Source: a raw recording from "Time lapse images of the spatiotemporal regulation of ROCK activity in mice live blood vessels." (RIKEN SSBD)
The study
Subcutaneous arterioles of living mice were imaged by two-photon microscopy before and after focal laser ablation. Mice carried FRET biosensors for ROCK, ERK or PKA, or a calcium sensor in smooth muscle; some received fasudil, hexamethonium, atropine or PBS.

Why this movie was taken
It is one of several control-group recordings with the ROCK sensor, for comparison with treated mice. Top: total sensor fluorescence (grey; structure, not activity). Bottom: FRET/CFP ratio relative to its baseline median, blue 0.8 through green 1.05 to red 1.3 (higher means more ROCK activity), dimmed where signal is weak, grey where a detector saturated. One optical plane, field 145 x 36 µm, 38 frames 5.01 s apart, 0 to 184 s. Frames 1-10 are baseline; 11-13 are black, with no images; the ablation fell in this pause, unfilmed, and imaging resumes at frame 14 (64 s). The presumed target is 54% across, 23% down. Limits: many cell types carry the sensor; the ratio is uncalibrated and unreliable in burned tissue and flowing blood; focus or stage shifts are uncorrected; channel identities are inferred.

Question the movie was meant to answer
Do the ROCK sensor ratio and the vessel's form change after focal laser ablation and, if so, where and when?

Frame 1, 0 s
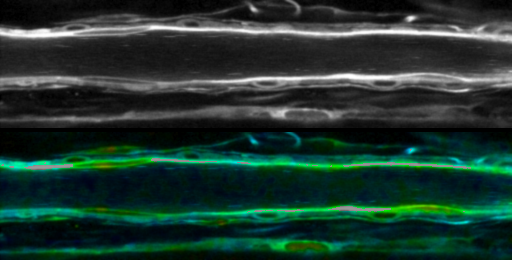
This arteriole is a muscular tube that sets local blood flow by changing its calibre. Endothelium lines the lumen, contractile smooth muscle normally wraps around it, and connective tissue cells and nerves lie outside. In smooth muscle, calcium drives myosin light-chain phosphorylation. ROCK, switched on by RhoA, prolongs it by inhibiting myosin phosphatase, so the muscle can hold tone without a continued rise in calcium. The experiment asks whether a focal burn, presumably on the upper wall near mid-length, raises ROCK activity there, along the vessel, or not at all, and whether the lumen narrows.

For now the vessel is intact and open: its walls run nearly parallel around a lumen of about 12 µm, with no local constriction. Fine streaks along the lumen suggest moving blood cells. Dark, axially elongated ovals in both walls are probably nuclei excluding the sensor; their orientation fits endothelial or adventitial cells better than circular muscle, but cell identity is uncertain. A separate band below may be connective tissue or a neighbouring vessel.

The ROCK ratio sits near or somewhat below its reference in most of the wall, with higher patches already present before injury. Much of the brightest inner wall is saturated and gives no activity reading.

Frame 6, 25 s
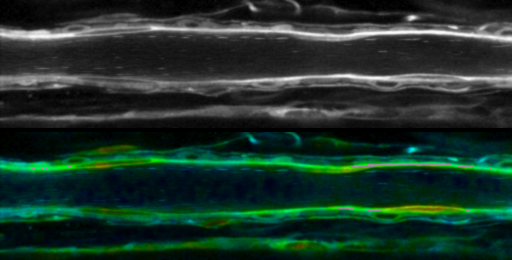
Still uninjured, the arteriole holds its calibre, so its muscle tone appears roughly steady, and streaks in the lumen show that blood is still flowing. Evenly spaced dashes beside the upper wall at 25 s may be one particle caught repeatedly as it passed.

Just downfield of the presumed target, toward the right, the upper wall bows inward by less than a micrometre, and the ratio there is slightly higher. A small smooth muscle contraction is possible, but the opposite wall does not move in to match. The nucleus-like oval in the band below fades from view at the same time, so a slight focus or tissue shift is the likelier cause.

In the right part of the lower wall, the ROCK ratio climbs gradually from about 10 s. This could be spontaneous activity, but the shift in plane and changing saturation also fit. Rises this small after ablation would therefore not be convincing evidence of a wound response.

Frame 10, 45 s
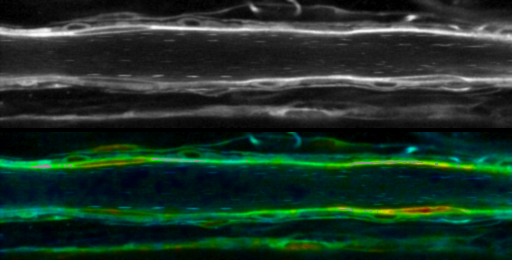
The arteriole reaches the end of baseline open and perfused. Blood streaks persist through the lumen, including a regularly spaced row beside the lower wall at 45 s that again fits one particle caught repeatedly.

The inward bow of the upper wall flattens mainly between 30 and 35 s, returning outward by roughly a micrometre by 45 s while the facing wall barely moves. Local smooth muscle relaxation is possible. However, the nucleus-like oval in the lower wall becomes thinner over the same interval, so a shift in plane or tissue position still fits better.

The right part of the lower wall keeps its high ROCK ratio, strongest in a short stretch at 45 s, yet the lumen beside it does not narrow. If the reading is real, ROCK there may be supporting existing tone, or the signal may come from non-muscle cells. The ratio has also crept up by a few percent in most of the field since 0 s, including the band outside the vessel, which dims as it does so; bleaching of the sensor is a likelier cause than ROCK acting everywhere at once. Any wound response must therefore exceed this creep and the already elevated patch, in a wall that can shift about a micrometre unprovoked.

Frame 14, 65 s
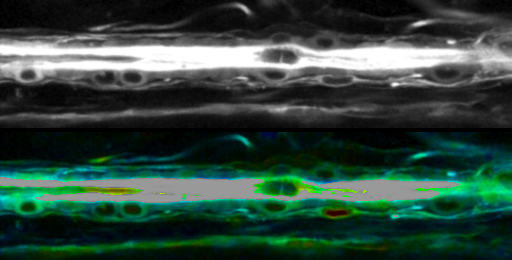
The arteriole has probably constricted hard along the whole field during the unfilmed interval after ablation. The formerly open lumen is reduced to a narrow slit on the left and otherwise not resolved, and no streaks of flowing blood remain. Its outer walls have also drawn inward, while the band below barely moves, so a stage shift alone is a poor explanation. A plane now grazing the inner wall could still exaggerate the closure.

Shortening circular muscle would thicken the wall and crowd the lining inward, which may explain the saturated core. Round, dark-centred cells now fill the outer wall, as smooth muscle cells cut crosswise would. The paired dark bodies near the target could be endothelial nuclei pressed together, or injury.

Calcium probably drove so rapid a closure. ROCK's role is unreadable in the saturated core. The readable outer wall stays near or below reference, and the high ratio inside one dim oval in the lower wall is not convincing activation.

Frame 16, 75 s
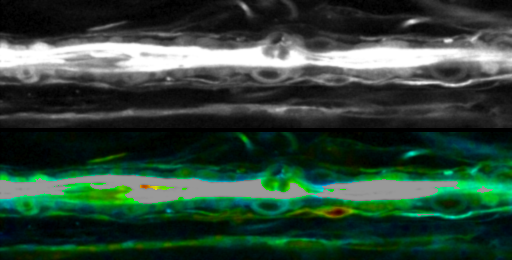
The arteriole stays constricted, with no open channel or blood streaks returning. On the left, the remaining slit shortens at 70 s to a lens-shaped pocket, then by 75 s becomes a hazy gap crossed by bright strands. Folded endothelium pressed together by continuing contraction could look like this, but the plane is also moving through the vessel: nuclei in the left lower wall drop out one after another, and the curved fibre outside largely disappears. Rounded cell profiles now bulge from the left upper wall, as shortened smooth muscle cells would.

Near the target, the paired bodies become smaller and rounder, joined by a third in the outer wall. This extension beyond the lining makes compressed endothelial nuclei a less complete explanation; injured, swollen cells or a new plane both fit.

The ROCK ratio edges up to around reference in parts of the left outer wall, too little to separate from the changing plane. The high-ratio oval persists but thins, and the core remains saturated.

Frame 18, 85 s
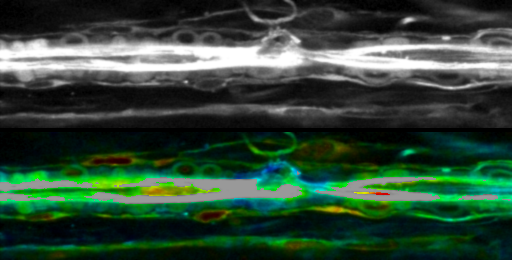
The arteriole now shows a slit of lumen on both sides of the injury while remaining pinched beside it. On the right the channel appears between 80 and 85 s and tapers toward the target; on the left the hazy gap sharpens into a longer slit. The outer walls barely move outward, and many new nuclei and a looped fibre come into view, so the plane probably moved nearer the vessel's axis rather than the muscle relaxing. My earlier reading of near-complete closure along the whole field was therefore probably overstated. Narrowing remains strong, and faint lines in the right slit do not establish renewed flow.

At the target, a ragged, bright-rimmed mass replaces the rounded bodies, favouring burned tissue over compressed nuclei. The low ratio there, reaching the facing wall, may reflect damaged sensor and cannot show ROCK inactivation.

The left slit reads above reference but is hemmed in by saturation. New dim, high-ratio ovals outside the muscle look like cells entering the plane, not spreading activation.

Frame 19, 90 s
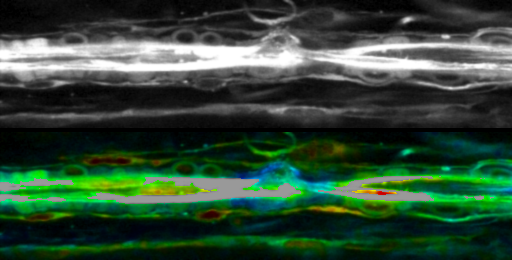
The arteriole holds its narrowed form: the lumen stays pinched beside the injury, the right slit keeps its width and taper, and the outer walls and their nuclei barely move. Smooth muscle is probably sustaining the contraction, with no visible sign of relaxing or tightening further. Faint lengthwise lines persist at the far right of the lumen, but they could be folds in the lining and do not establish flow.

At the target, the ragged mass settles into a smoother peak and loses part of its bright rim, while the looped fibre above it dims. Burned tissue may be collapsing, or the plane may still be drifting slightly.

The left inner wall becomes readable as saturation recedes, with a ROCK ratio around or modestly above reference. The high patch at the right slit's lower edge widens, but it borders saturated pixels. Neither shows convincing new activation, and the low ratio persists at the burn.

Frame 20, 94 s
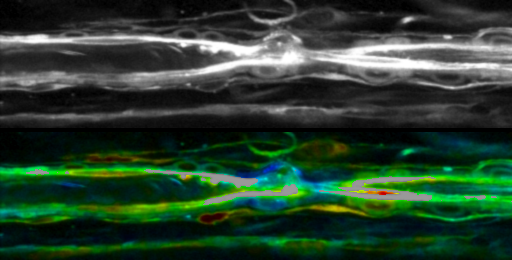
The arteriole's left segment springs open within one 5 s interval, while the pinch at the burn and the narrow right segment hold. The left lumen is now roughly 7 to 8 µm wide, still below its baseline of about 12 µm, and tapers to a closed end at the injury. Its wall thins, the rounded smooth muscle profiles flatten and the nuclei beside them are squashed, while fibres and cells outside barely move. A plane shift therefore explains little of this, and the left-sided closure I had partly attributed to focus now looks largely real.

Blood pressure probably forced this segment open, with the pinch acting as a plug; active relaxation cannot be excluded. Short oblique streaks suggest moving blood, but not passage through the injury. Small bright bumps on the upper wall beside the pinch could be folded endothelium or adhering blood cells.

The newly readable left wall has a ROCK ratio near or modestly above reference. Opening thus needs no obvious ROCK fall, though earlier saturation prevents a full comparison.

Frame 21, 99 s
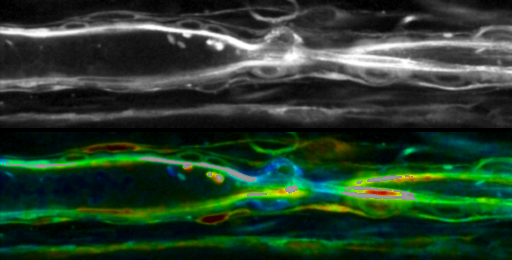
The arteriole's left segment keeps widening and regains its baseline calibre away from the injury, about 12 to 13 µm, while the pinch at the burn holds. The right segment opens a little too, from about 3.5 to 5 µm, but stays narrow. Both left walls move apart and thin, and the upper wall carries its neighbouring nuclei outward. Continued distension by blood pressure against a closed end fits this well, but smooth muscle there must now be yielding or relaxing.

The bumps beside the pinch resolve into separate bodies of about 2 µm, some on the upper wall and others free in the lumen. Platelets gathering near the injury are now more likely than the folded endothelium I suggested; cell fragments remain possible. Their compact outlines, where streaks appeared at 94 s, suggest blood there is slow or stalled. Similar bodies also appear in the far end of the right lumen.

ROCK ratio in the left wall stays near reference, with a higher strip in the lower wall. The high patch beside the right lumen enlarges as saturation recedes, so a true rise is uncertain. The burn still reads low.

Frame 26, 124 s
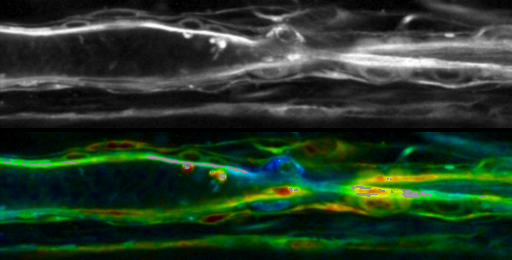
The arteriole's two sides now diverge. The left segment stays distended and its blind end creeps about 5 µm farther, under the burn, so the pinch has begun to open from that side. The right segment, having widened to about 6 µm by 109 to 119 s, narrows to roughly 3 to 4 µm by 124 s. Both right inner walls thicken inward, while the outer nuclei and fibres barely move, so renewed smooth muscle contraction fits better than a focus shift, although one frame cannot show that it will last. Bodies at the far right of the lumen shift only a micrometre or two between frames, so blood is nearly stalled there as well as on the left.

ROCK ratio in the upper wall just right of the pinch climbs stepwise from 99 to 119 s, before this narrowing, by more than the slow creep of the band outside the vessel. Unsaturated cells in the lower wall beside and facing the burn also read higher, while the more distant left wall stays near reference. This is the first plausible local ROCK rise, perhaps helping hold the constriction, but neighbouring saturation limits confidence. The upper-wall peak falls again at 124 s as that wall thickens, so it may not be sustained.

Two clusters of small bodies stay on the left wall while others shift in the lumen, strengthening the case for adhering platelets.

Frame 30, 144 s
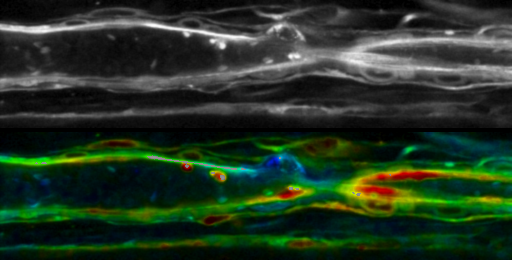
The left lumen keeps opening beneath the burn: its blind end advances roughly another 9 µm by 144 s, until the burned mass forms a cap bordering it. The stretch that still separates the two lumens therefore shifts from the burn itself to just beyond it, on the right. Pressure in the left segment is probably prising apart walls the injured muscle no longer holds. The right segment reopens to about 5 to 6 µm by 129 s, dips at 139 s and widens again by 144 s, so the renewed contraction I favoured at 124 s did not last. Nuclei in the lower wall change outline in step, so small tissue or plane shifts probably contribute; brief changes in tone or pressure remain possible.

ROCK ratio on both walls just right of the pinch is now clearly above reference and above the creep shared by the left wall and the band outside the vessel. This strengthens the case for local activation, perhaps sustaining constriction beside the injury. Yet the upper-wall ratio weakens whenever that wall thickens, at 124 and 139 s, and recovers within 5 s, so its swings probably reflect which layer is sampled rather than ROCK cycling. The burn still reads low.

Small bodies multiply in the distended left lumen and change position between frames, while the wall clusters stay put: probably platelets or blood cells drifting slowly in a blind end. A bright pair also emerges at the opening tip, where the walls had been pressed together.

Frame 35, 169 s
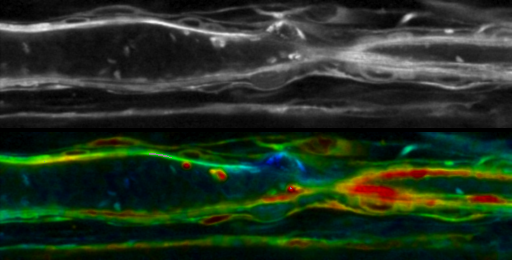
ROCK reporting strengthens beside the injury while the arteriole still changes shape. To the right of the closed stretch, the high-ratio zone now joins around the tapered end of the lumen and extends along the upper wall, and a separate high patch farther along the lower wall grows from about 154 s. Saturation has cleared here, and the gain since 45 s is about twice the creep of the band outside the vessel, so this is better evidence of real ROCK activation than the earlier swings. It probably helps smooth muscle hold this side narrow. Near its taper the right lumen thins from about 6 to 5 µm between 149 and 169 s, as tightening would, but a nucleus in that wall fades too, so focus contributes. The left segment widens by about another micrometre; its wall's ratio rises no more than the outside band.

Facing the burn, a cell in the outer lower wall that has read low since soon after injury bulges outward, mostly between 164 and 169 s, into a smooth, low-ratio dome about 14 µm long. Because the dome takes the place of that cell, swelling or blebbing of an injured cell fits better than fluid collecting between wall layers, though fluid remains possible; the flanking wall is steady, which argues against a plane shift.

In the left lumen, a loose group of small bodies drifts only a few micrometres per frame, toward the pinch between 159 and 169 s, consistent with nearly stalled blood. The wall clusters remain attached.

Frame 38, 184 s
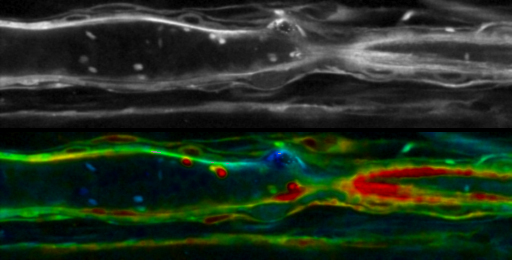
The arteriole ends the movie still occluded, now over a short stretch just beyond the burn, with ROCK reporting still strengthening on the narrow right side. The high-ratio zone forms a nearly continuous V around the tapered lumen and along both walls. Since 45 s the ratio on both right walls has gained about twice as much as in the band outside the vessel, which has crept up throughout, probably as the sensor bleaches. The left wall has gained no more than that band. Such a focal rise supports ROCK helping hold contraction there. It became readable well after the closure, however, so it cannot be shown to have triggered it. The left segment ends about a fifth wider than at baseline away from the injury, while the right lumen is only about 3 to 5 µm. By 184 s the inner wall looks thicker near the taper, but tightening cannot be separated from a focus shift.

In the left lumen, bodies attached to the upper wall read high, higher than when first seen, as does the brightest one at the tip, whereas drifting ones read low. In other work RhoA-ROCK signalling contributes to platelet shape change and secretion (PMC5040254), so adhesion may be activating these; different cell types, bleaching or autofluorescence could also explain the contrast. A probable single body in the right lumen drifts only 2 to 3 µm in 15 s, so blood remains nearly stalled there too.

The dome persists without clear growth.

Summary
This arteriole sets blood flow through the tone of its circular smooth muscle. Calcium starts contraction, and ROCK can prolong it by inhibiting myosin phosphatase. From 0 to 45 s the vessel was open at about 12 µm and perfused, with uneven ROCK ratio and small wall shifts before injury. At 65 s, the first image after ablation, it had constricted strongly along the field, although the plane probably exaggerated the closure. Burned tissue became clear at the target by 85 s.

Between 90 and 99 s the left segment reopened to baseline calibre, probably pushed open by blood pressure as its muscle yielded. It kept widening, to about a fifth above baseline by 184 s, and its blind end crept more than 20 µm under the burn, leaving the vessel closed just beyond it. The right segment opened from about 3.5 to 6 µm between 90 and 119 s, fluctuated, and ended at about 3 to 5 µm. Blood on both sides of the plug nearly stalled, and probable platelets stuck to the left wall. ROCK ratio rose beside the pinch on the right from about 99 s, becoming strong and continuous by 169 to 184 s. The burn itself read low, probably from damaged sensor.

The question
Partly answered. Form clearly changes: comparing 45 with 65 s shows constriction, 90 to 99 s shows the left segment reopening fully and the right only slightly, and 184 s shows a short closed stretch remaining. ROCK ratio probably also rises, mainly in the narrow wall right of the burn. The first plausible rise is at 99 to 119 s, with the best evidence at 154 to 184 s, when saturation has largely cleared. The ratio also creeps up in the band outside the vessel, by about 0.07 between 45 and 184 s, probably from bleaching. The right walls gain about twice that; the distended left wall gains no more than the band, so it shows no convincing response.

Onset cannot be timed, because ablation was unfilmed and saturation hid the inner wall afterwards. Focus shifts, the creep and the uncalibrated ratio also limit confidence. The movie therefore supports ROCK in sustaining contraction, but cannot show that it triggered it. In four other untreated or vehicle recordings of this set, no readable stretch of wall reached so high a ratio, although saturation hides part of some walls; this single response should not be taken as typical.

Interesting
The two sides of one injury behave differently (90 to 184 s): the left distends and prises open the walls under the burn, while the right stays narrow with high ROCK ratio. Upstream pressure may stretch the left, while low pressure lets the right stay contracted. The divergence is clear; the cause is a guess. Mapping flow direction before ablation, and repeating with fasudil, would test it.

Attached bodies in the left lumen read high, whereas drifting ones read low (from 99 s), and the attached ones climb with time. Adhesion may activate platelet RhoA-ROCK. Confidence is low to moderate, since cell type, bleaching or autofluorescence could differ. A platelet label, a ROCK-insensitive sensor and following single bodies as they attach would help.

A smooth, low-ratio dome about 14 µm long bulges from the outer lower wall facing the burn, mostly between 164 and 169 s, and persists. It takes the place of a cell that had read low since soon after injury, so a swelling or blebbing injured cell is likelier than fluid between wall layers. Its appearance is fairly certain, its identity is not. Z-stacks with membrane, plasma and cell-death dyes would distinguish these.

